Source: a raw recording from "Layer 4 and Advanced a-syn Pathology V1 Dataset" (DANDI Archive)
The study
Alpha-synuclein preformed fibrils, which seed Lewy-like aggregates, were injected into mouse primary visual cortex (V1), and neuronal calcium was imaged there in vivo. One set of mice was used for layer 4 at 3-6 months after injection, another (Thy1-jRGECO1a) for advanced pathology at 11-13 months.

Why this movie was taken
It is one of many runs in the advanced-stage set, 12 months after injection; it was not chosen for its content and may be uneventful. The files do not say whether this mouse got fibrils or was a control. The run is labelled DG, read as drifting gratings; stimulus times are not stored. Two-photon imaging of jRGECO1a, a red calcium indicator in excitatory neurons that brightens when they fire and does not label aggregates. Left: fluorescence. Right: dF/F against each pixel's 30th percentile in the clip, black 0% to white +22%; fine speckle is noise and embossed edges are tissue motion. 150 frames, 0.4 s apart (four 10 Hz frames averaged), 0-59.6 s of clip time, an excerpt of a longer run. Frames were rigidly aligned and smoothed in time and space, so brief or faint events are blunted. Bleaching is uncorrected. Scale unknown; the picture may be rotated or mirrored.

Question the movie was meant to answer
What calcium activity, if any, appears in this V1 field during the run, where and when?

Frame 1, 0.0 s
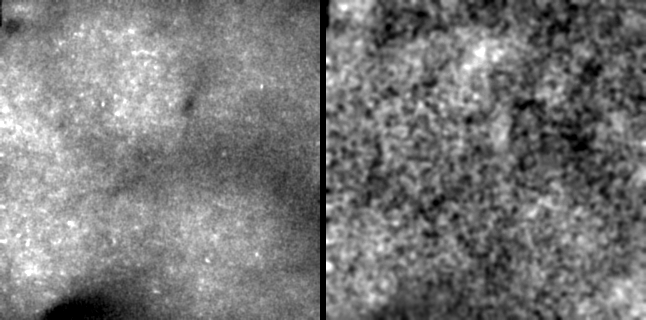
This is the excitatory network of mouse primary visual cortex, where dendrites, axons and cell bodies carrying jRGECO1a form a dense mesh around blood vessels. When a neuron fires, calcium enters through voltage-gated channels and binds the indicator, which brightens within tens of milliseconds and dims as calcium is removed; in Thy1-jRGECO1a mice, somatic responses in anaesthetized V1 halved in about 110-180 ms [PMC6181368]. In V1 generally, drifting gratings drive neurons tuned to their orientation and direction. The study asks how this activity fares a year after alpha-synuclein seeding, but aggregates are not labelled and this mouse's treatment is unknown.

The clip opens with the tissue already about 10% above baseline across the field. Fine-grained neuropil fills it, with scattered bright puncta that are probably neurite segments or boutons; jRGECO1a accumulating in lysosomes, reported for Thy1 lines [PMC6181368], or autofluorescent lipofuscin is also possible. No cell bodies stand out clearly. Unlabelled vessels probably account for the dark area at the tissue's edge and, by shadowing deeper tissue, the dim band across the field.

In dF/F, a small cluster in the neuropil sits about 8 points above the rest of the field, with a second patch beside the small dark slit, likely a vessel. These may be local calcium elevations already under way, but a single frame cannot exclude tissue displacement; a decay over the next seconds would favour activity.

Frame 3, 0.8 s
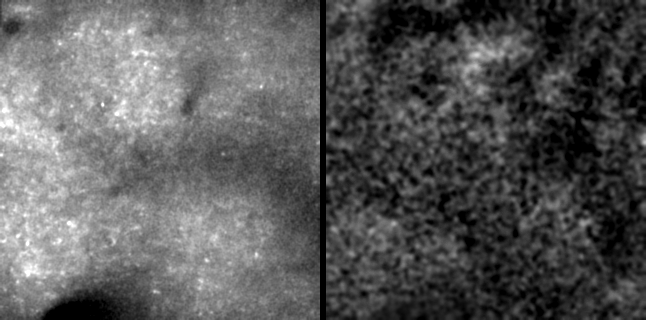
The network's signal falls across almost the whole field in under a second, from about 10% to 5% above baseline. Neuropil on both sides of the dim band loses dF/F together, step by step through 0.4 s, and no cell body lights up. Calcium clearance after shared population activity that began before the clip is fast enough to do this. In V1 generally, neuropil signal pools many axons and dendrites, so it can rise and fall together without any single neuron standing out. A small axial shift of the tissue could also dim the field, as could loss of background light, so the cause stays open.

The upper cluster loses as much dF/F as the rest of the field, from about 18% to 12%, so it keeps its lead of some 7 points while riding on the shared fall. The patch beside the slit weakens rather more but remains above its surroundings. These neurites may still be active, or may sit at a slightly different focus from their baseline.

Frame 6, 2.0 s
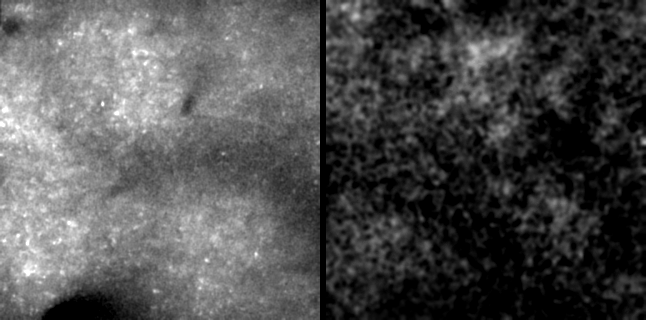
The neuropil signal keeps falling, but no longer evenly: from 0.8 to 2.0 s the loss in dF/F is deepest in the dim band's darkest end and continues through the tissue below it, while the neuropil above the slit hardly changes. This weakens my earlier reading of shared calcium clearance, though not because the vessel shadow has changed. Bright neuropil beside the band loses about as much absolute light as the band does, and the same loss looks larger as a fraction where the tissue is dim. Light that the shadow does not attenuate would behave this way, such as fluorescence from active or moving neurites outside the focal plane, or stray light. A small axial shift and some calcium decline may be mixed in.

The upper cluster stays about 9 points above the field without a decay of its own, and the patch beside the slit also persists. A brief burst should have faded by now, so these neurites are either still being driven or have shifted relative to the focal plane. No cell body shows a distinct transient.

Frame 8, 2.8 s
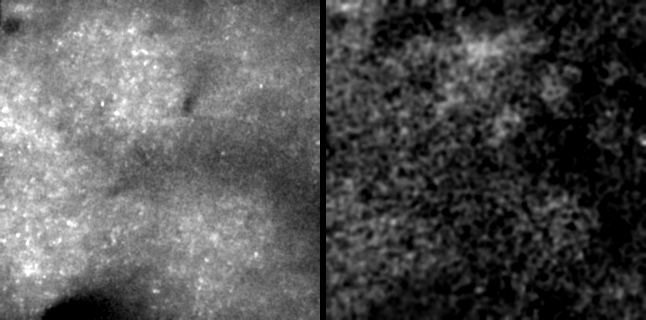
The neuropil stops dimming as a whole and splits: on the side away from the dim band's darkest end, its dF/F creeps up by about 1.5 points through 2.4 and 2.8 s, while tissue around and above that darkest end stays level or falls by about as much. The rise is only slightly above the speckle and spread over a wide area, with no cell body or single process leading it. Weak shared input to these neurites could raise calcium this way. A slight tilt of the tissue could also make two sides change in opposite directions, and the slit-like vessel shows no clear change that would settle it.

The upper cluster persists, and weaker patches remain near the slit. Nearly three seconds without clear decay makes one brief burst unlikely for the cluster; sustained firing or a lasting change in focus remain possible. No stimulus-locked response can be identified.

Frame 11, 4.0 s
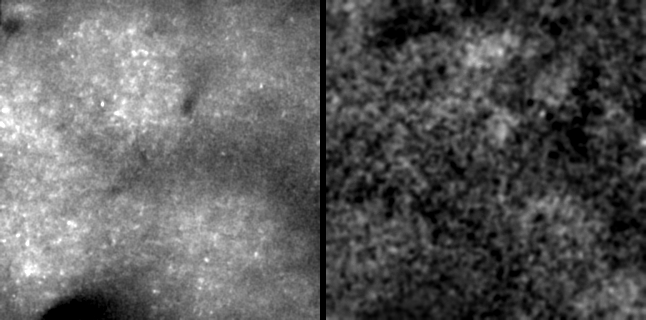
The neuropil that had dimmed most now recovers. Around the dim band's darkest end, dF/F changes little until 3.6 s, then rises by about 4 points by 4.0 s, and the tissue above and below that end rises with it, while the opposite side gains less than a point. The vessel outlines do not visibly change with this rise, so tissue settling back to its earlier depth is possible but not shown. A new input reaching neurites on one side of the field first is at least as plausible, and so is added background light, because the gain is largest as a fraction where the tissue is dimmest.

Below the band, a broad neuropil patch that was already faintly elevated also brightens, though less than the shadowed tissue. If calcium is entering, the rise should fade over the next second or two.

The upper cluster persists past four seconds without clear decay, and the patch beside the slit brightens again, to about 7 points above the field. Sustained firing and altered focus both remain possible; no cell body lights up.

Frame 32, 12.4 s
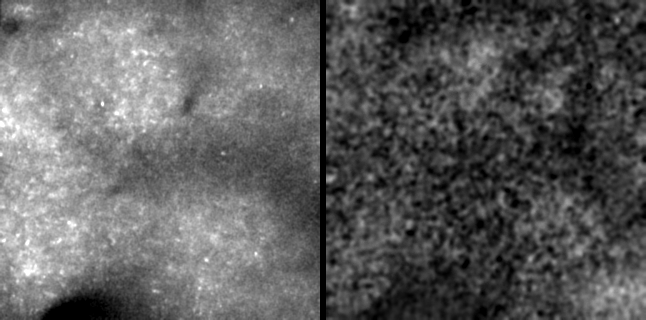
The neuropil gives brief field-wide pulses instead of one slow swing. The rise that began at 4.0 s peaks at 4.4 s, about 8% above baseline, and is gone by 5.6 s; dF/F rises again at 6.8 and 8.4 s, sinks to a low near 11.6 s, then pulses once more at 12.4 s. The peaks at 4.4, 8.4 and 12.4 s are 4 s apart. Repeated visual input to the whole population would produce such spacing, and in other V1 work neuropil follows moving gratings more reliably than cell bodies do [PMC5519560]. Stray light from the stimulus could keep the same time, and no stimulus record is available to check.

The sharper pulses add nearly as much light in the dim band as in bright neuropil, so part of the signal probably comes from outside the focal plane or from stray light. The far corner beyond the band gains most, more than a uniform background would give, so a regional response is possible there. Depth shifts alone fit the even spacing poorly.

The upper cluster outlasts the low but is dimmer than at 4.0 s, and the patch beside the slit fades into the field. Eight more seconds of slow decline suit a focus offset better than bursts, though sustained firing is not excluded. No cell body leads.

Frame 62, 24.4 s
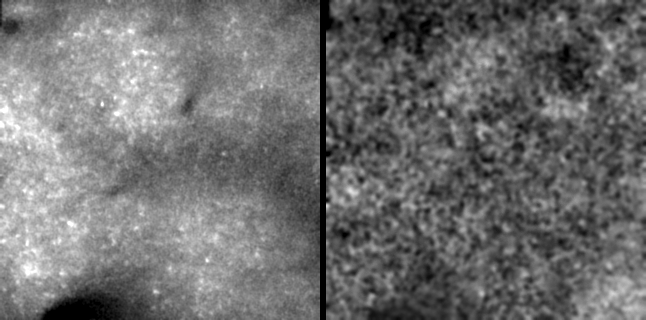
The neuropil keeps pulsing at the same 4 s spacing. It falls by 13.6 s, peaks at 16.4 s, drops to a deeper low at 17.6 s, then reaches about 9% above baseline at 20.4 s and again at 24.4 s, with smaller rises between at 18.8 and 22.0 s. Most of the fall after 20.4 s takes only 0.8 s, and the rise to 24.4 s is as quick, about as short as the averaging of frames allows. Peaks that return on one beat favour a timed drive, probably the visual stimulus, over wandering depth. Another grating run from this mouse also repeats every 4.0 s, whereas a run without stimulation shows no such beat.

The pulses favour the far corner and the band's darkest end. Their extra light changes little with how bright the tissue is, so evoked calcium is probably mixed with light from outside the focal plane or from the stimulus itself.

Beyond the slit, a new bright patch borders a new dark one at 24.4 s. Such a pair points to displaced tissue more than to local firing, so small movements occur as well.

The upper cluster stays above its surroundings even at the lows, but its lead has shrunk to about 3 points at the 24.4 s peak. No cell body shows a distinct transient.

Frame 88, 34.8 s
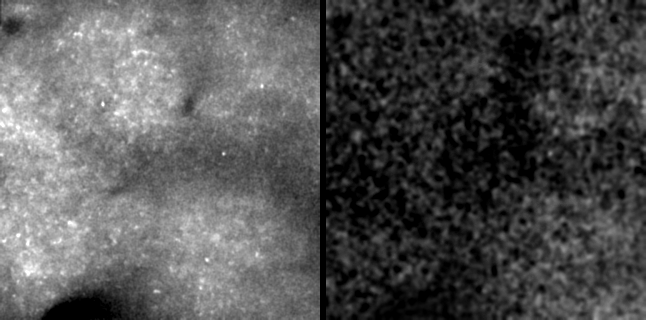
The neuropil gives another pulse on the 4 s beat, reaching about 8% above baseline at 28.4 s, and then falls below its earlier lows by 29.6 s. It hovers near baseline for several seconds, with only a slight rise at 32.4 s, and regains about 4% at 34.8 s, roughly midway between beats. Bleaching is too gradual to cause the abrupt step after 28.4 s, so either the shared drive weakened or the tissue moved.

Movement has direct support. From about 29 s the punctum inside the dim band grows clearly brighter and stays so through 34.8 s, with no rise and decay like firing, so it has probably come into focus. Neurites near the tissue's upper edge begin to brighten slowly from about 30 s. A lasting small change of depth or tilt therefore probably accompanies the lower level.

The 34.8 s rise is uneven: neurites beyond the slit, below the band and at its darkest end gain most, while a strip above the slit stays low. This may be regional input, displacement or both.

The upper cluster remains faintly visible around 31 s but no longer stands out at 34.8 s, so its elevation was not permanent. No cell body shows a distinct transient.

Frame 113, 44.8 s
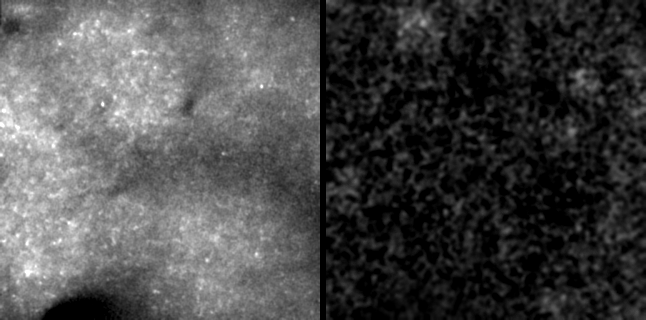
The neuropil's pulses become small but keep their beat. It peaks 2-3% above baseline at 36.4, 38.0 and 40.4 s, sinks to about 1.5% below baseline at 43.2 s, matching the low at 29.6 s, and rises to about 2% by 44.8 s. The 36.4, 40.4 and 44.8 s peaks still fall close to every 4 s, so a timed drive probably continues; a smaller response, adaptation of the neurons or the changed focal position could each reduce it. Bleaching probably deepens the low.

The original upper cluster is now level with or below the field and does not return. A different group of neurites, nearer the tissue's upper edge, has brightened steadily and stands about 5 points above the field by 44.8 s; a compact patch beyond the slit rose between about 34 and 38 s and also holds. Neither shows the rise and decay of a firing burst. Puncta in the upper-edge group grow sharper in fluorescence while the punctum inside the band dims again, so neurites are probably moving into and out of focus, though sustained calcium in the new sites is not excluded. No cell body shows a distinct transient.

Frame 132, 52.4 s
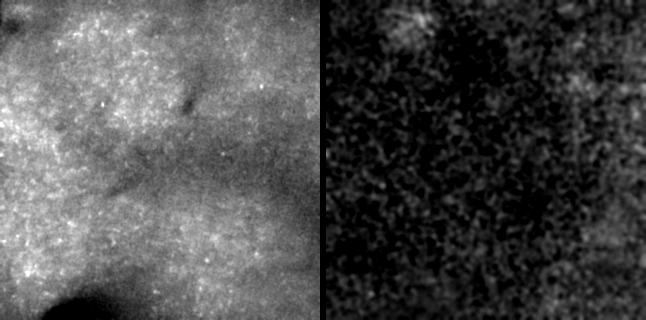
The neuropil pulses more often, rising briefly at 46.8, 48.4, 50.8 and 52.4 s with lows between them, the deepest near 49.6 s at about 3% below baseline. The 48.4 and 52.4 s peaks keep the 4 s beat and the other two fall between beats, as extra rises did earlier at 6.8, 18.8 and 22.0 s. Input arriving at both the start and the end of a repeated stimulus could give this pattern, but without stimulus times that is a guess. Rises and falls of under a second are fast for depth drift, and such regular timing does not favour it.

Recovery favours neurites toward the far edge and at the band's darkest end, while the opposite side stays low. Neurons with receptive fields nearer the stimulus could respond more there; tilt or uneven background light remains possible.

The neurites near the upper edge barely follow the lows, staying about 6 points above the field, and their puncta remain sharp. Between them and the slit, a dark dF/F patch has deepened where the original cluster lay, now about 3 points below the field. One group gaining while its neighbour loses, without bursts, strengthens the case for changed focus; sustained activity in the new group is not excluded. No cell body leads.

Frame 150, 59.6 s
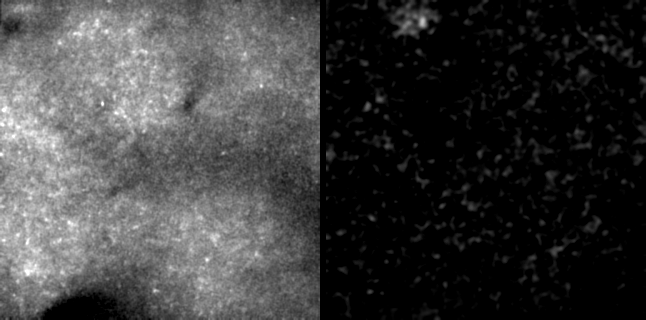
The neuropil falls to the lowest level of the clip, about 5% below baseline at 54.4 s, and makes one more brief excursion. dF/F rises to its peak at 56.8 s, most strongly toward the far edge and around the band's darkest end, then collapses by 57.6-58.4 s. The peak comes 4.4 s after the one at 52.4 s and repeats its gradient, so it probably belongs to the same timed series: shared visual input, with some light from outside the focal plane or from the stimulus. A tilt is still possible, but a movement timed to that beat would be needed. The weak return at 59.6 s is spread more evenly. The late lows probably also include bleaching.

Below the band's darkest end, a small spot outlasts the falling neuropil until about 58.0 s. It may be a bouton or short neurite clearing calcium, but it is barely above the speckle.

The neurites near the upper edge dim with the field near 58 s and regain a compact core, keeping a lead of at least 6 points; changed focus still explains their persistence best. The original cluster does not return. The clip ends with no clear cell-body transient. The rhythmic neuropil signal may be a response to gratings, but the stimulus times needed to show it are missing.

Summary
In this V1 field, excitatory axons and dendrites form a neuropil mesh around probable vessels; jRGECO1a brightens when firing admits calcium and dims as calcium clears. The neuropil starts about 10% above baseline and pulses briefly across the whole field close to every 4 s throughout the clip, with smaller extra rises between beats. Pulses reach 5-9% until 28.4 s, after which the level steps down and most rise only to 1-4%. Lows include 11.6, 17.6, 29.6, 43.2 and 49.6 s, and the lowest, about 5% below baseline, is at 54.4 s. The slow decline is as expected from bleaching, but the step after 28.4 s is too abrupt for that and comes as puncta change focus. No cell body shows a distinct transient.

Two neurite groups drift in opposite directions. The original upper cluster loses its lead steadily and is level with the field by about 40 s, while a separate group nearer the tissue's upper edge brightens from about 30 s and persists to the end.

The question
The movie answers this partly. The main candidate activity is a field-wide neuropil pulse at 4.4, 8.4, 12.4, 16.4, 20.4, 24.4, 28.4, 32.4, 36.4, 40.4, 44.8, 48.4, 52.4 and 56.8 s, strongest in the far corner and along the far edge. Extra rises come at 6.8, 18.8, 22.0, 34.8, 38.0, 46.8 and 50.8 s. This beat favours a stimulus-locked signal over depth drift: a second grating run from this mouse also repeats every 4.0 s, and a run without stimulation does not. The pulses are not clean calcium, however. Outside the far corner and edge they add nearly equal light to bright neuropil and to the dim band, and appear even over the large dark vessel, so out-of-focus fluorescence or stimulus light probably contributes. The slow patches suit focus change better than bursts. Averaging and smoothing could hide brief cell-body transients. Without stimulus times no pulse can be assigned to a particular grating, and nothing here shows an effect of alpha-synuclein.

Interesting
1. The pulses keep a beat of about 4 s for the whole minute, with extra rises near the half-beat. Evoked neuropil calcium is likely to be part of them, since in other V1 work neuropil follows gratings reliably [PMC5519560], and in this mouse's other grating run bright structures brighten in proportion, as an indicator should. Here the neuropil's texture gains only about a third to a half as much as the mean. Rhythm: high confidence; the share that is calcium: low. Align raw 10 Hz traces with stimulus, running and pupil records, and record once with the laser shuttered to measure stimulus light.

2. The original cluster fades while a second group emerges nearer the upper edge, where puncta sharpen in fluorescence by about 36 s. A slow change of tilt or depth could exchange neurites in focus; local sustained calcium is possible. The change of site is certain, its cause is not. Compare with a z-stack and a calcium-insensitive label.

3. Bright puncta persist without clear transients. They may be boutons, neurite segments, jRGECO1a accumulated in lysosomes, as reported in Thy1 lines [PMC6181368], or lipofuscin in aged tissue; indicator-filled swellings are more speculative. Low confidence. Test emission spectra, then match to post-mortem staining for lysosomes, lipofuscin and phosphorylated alpha-synuclein, with treatment identity known.

